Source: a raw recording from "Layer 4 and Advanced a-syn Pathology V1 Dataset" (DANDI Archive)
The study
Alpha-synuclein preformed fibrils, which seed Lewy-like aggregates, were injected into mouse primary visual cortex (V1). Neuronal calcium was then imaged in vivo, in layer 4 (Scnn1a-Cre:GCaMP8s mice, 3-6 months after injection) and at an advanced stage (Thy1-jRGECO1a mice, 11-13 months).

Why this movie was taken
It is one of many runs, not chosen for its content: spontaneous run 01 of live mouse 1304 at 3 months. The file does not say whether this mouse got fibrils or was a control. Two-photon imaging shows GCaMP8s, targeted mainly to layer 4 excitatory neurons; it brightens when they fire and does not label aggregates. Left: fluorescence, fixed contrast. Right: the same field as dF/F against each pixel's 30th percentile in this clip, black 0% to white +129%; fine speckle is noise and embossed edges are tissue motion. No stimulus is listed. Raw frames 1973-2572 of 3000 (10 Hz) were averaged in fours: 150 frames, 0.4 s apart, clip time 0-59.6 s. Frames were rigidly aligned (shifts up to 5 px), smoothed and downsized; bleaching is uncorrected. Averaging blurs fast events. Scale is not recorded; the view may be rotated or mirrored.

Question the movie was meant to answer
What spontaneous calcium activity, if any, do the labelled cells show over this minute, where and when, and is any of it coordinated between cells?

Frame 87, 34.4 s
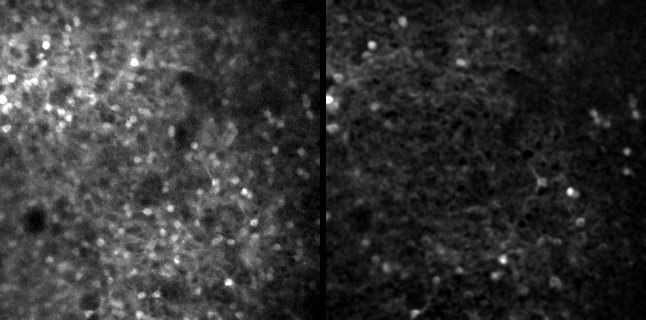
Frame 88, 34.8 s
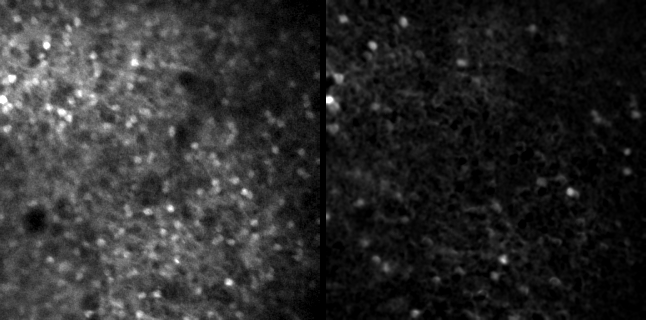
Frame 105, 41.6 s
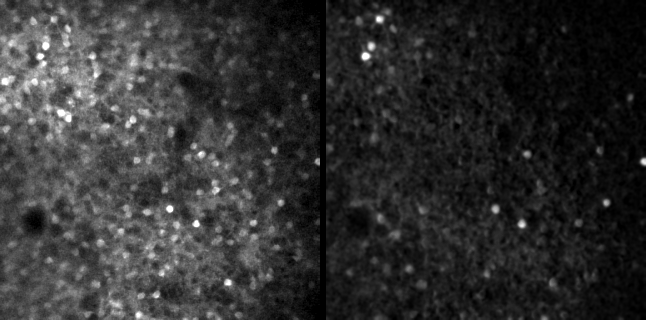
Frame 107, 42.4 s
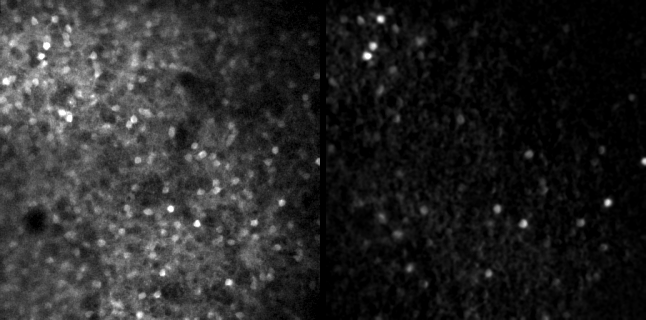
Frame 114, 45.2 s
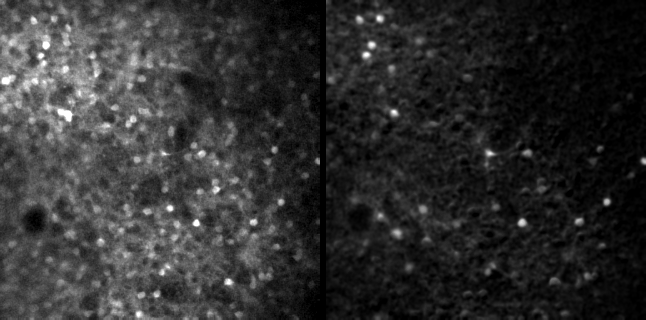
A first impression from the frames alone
Long persistent active state in a layer 4-enriched population, ending almost together. Seen: from about 34-36 s many separated somata hold raised calcium. Several stay bright for more than ten seconds, far longer than GCaMP8s decay after one burst, and most drop together at 53-54.4 s while resting somata stay sharp. Basis in the earlier notes: joint stops and mean activity exceeded time-shifted traces. Inference: staggered entry with a shared exit looks more like removal of a permissive drive (arousal, thalamic or recurrent) than one triggered burst. Multi-second single-cell plateaus without a listed stimulus are unexplained by the background. They cannot be assigned to alpha-synuclein because treatment is unknown.

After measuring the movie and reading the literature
Scattered visual-cortex cells fall quiet together once
In one resting recording from mouse visual cortex, dozens of scattered nerve cells that had been active for many seconds went quiet within about three seconds of each other, but the idea that they had started at clearly scattered times and stopped much more tightly did not survive a stricter test.

First what came out against the claim. The finding proposes scattered starts and a nearly common exit. Uncorrected, this looks right: of 42 well-separated ROIs that were high at 46-50 s, 32 end between 52 and 54.8 s, and the best 2.8 s window holds 32 ends but 18 onsets. Once the signal shared with inactive cells, neuropil and residual movement is removed, 12 of 32 end in that window and the best windows hold 17 ends and 18 onsets. Much of the tight exit is therefore field-wide signal, although regression can remove true activity too. ROIs active at 30-36 s also began together (23 of 24 in one 2.8 s window), so 'staggered entry' depends on the window chosen.

What remains is narrower. Long calcium plateaus are real: 21 of 32 corrected ROIs last 10 s or more. A joint stop at 53.2 s is real in this clip: 18 of 282 separated, corrected ROIs step down together, against 11 at the 95th percentile and 14 at the maximum of time-shifted traces. The group builds as a ramp from about 35 s. A focus change is unlikely as the main cause: inactive ROIs change by -5.5% against -30%, the fall takes 1.5-1.8 s, and the same cell bodies remain visible. But the resting pattern does change slightly (0.978 against 0.995 split-half) and the 52 s frame is among the five worst matches.

The cause is untested. Recruitment follows movement at 30-32 s and the stop follows a slight disturbance at 52 s, which suggests a change of state or gaze, yet movement does not predict stops across movies. No pupil, running, gaze, screen, spike or treatment record was available. The required tests on all 3000 frames, on raw 10 Hz spikes and between fibril and control mice could not be run.

Across movies, the corrected stop passes chance in 2 of 5, marginally (1149 6m and 1304 169), where the uncorrected test had passed in 5 of 5.

Processing: averaging four frames blurs timing by 0.4 s but cannot make 10 s plateaus. A 30th-percentile baseline and 60 s excerpt can hide slower trends and cut off plateaus, and the clip is one fifth of the run, so the event's rarity is unknown. Rigid alignment leaves depth motion. One optical plane cannot tell depth change from weak activity.

The nearest opened paper, PMC9512619, reports prolonged and suppressed responses to spontaneous fidgets, Scnn1a cells included. What is left as new is one joint stop after long plateaus: a new case of a known kind.

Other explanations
Shares add to about 1 with the 0.6 above.
1. Intrinsic assembly ending without an external change: 0.15; fits, but nothing here tests it.
2. Neuropil or global brightness as the main source of the shared exit: 0.15. For: neuropil falls from +0.12 to -0.06, and ends in the window drop from 32 of 42 to 12 of 32 after regression. Against: 18 ROIs still stop together vs 11.
3. Small focal or lateral movement: 0.07. For: pattern match 0.978 below split-half 0.995, worst-five match at 52 s, inactive cells -5.5%. Against: -30% in the ensemble, fade over 1.5-1.8 s rather than a jump, same somata visible.
4. Slow sensor or calcium handling: 0.03. Cells fade with tau 1.5-1.8 s, too fast for 10-20 s plateaus. Isolated transients here have median tau 0.86 s (n=32).
Gaze shift (inside the 0.6): would predict one group off, another on; starts at the stop are within chance (6 vs 14). Fibril pathology: untestable, treatment not stated.

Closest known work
Nearest: PMC9512619 (opened in part). Mouse visual cortex two-photon imaging including Scnn1a and layer 4; about 47% of neurons change at a spontaneous fidget, with prolonged 'active' (12%), 'phasic' (13.9%) and 'depressed' (21.3%) types, followed to ~6 s after onset. Same: shared multi-second cell-specific changes. Differs: filmed behaviour, aligned to onset, GCaMP6f. Left as new: only a joint stop after plateaus of 10 s or more, in one clip.
PMC5030095 (opened in part): V1 layers 2/3 and 4 during running; in darkness excitatory cells largely non-responsive; differs in having running records.
PMC8376248 (opened in part): spontaneous layer 2/3 V1 ensembles and running-correlated cells; differs in layer and in following weeks.
PMC8643497 (opened in part): fibril-seeded S1 layer 2/3, more spontaneous activity, more synchrony with whisking, none when stationary; differs in area, layer and known controls.
PMC10060165 (opened in part): jGCaMP8 sensors; decays of a few hundred ms or less in the passages seen.

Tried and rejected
Slow-entry/sharp-exit asymmetry: lost after regression. Repeat in 5 of 5 movies: reduced to 2 of 5, marginal. Two-group switch at 53 s: A-B correlation -0.13 before 48 s and starts within chance. Spatial clustering: mean pairwise distance 160 px, inside the active-cell null 157-181. Movement as a general predictor of stops: no consistent sign. Focus change as main cause: unlikely, not fully excluded.

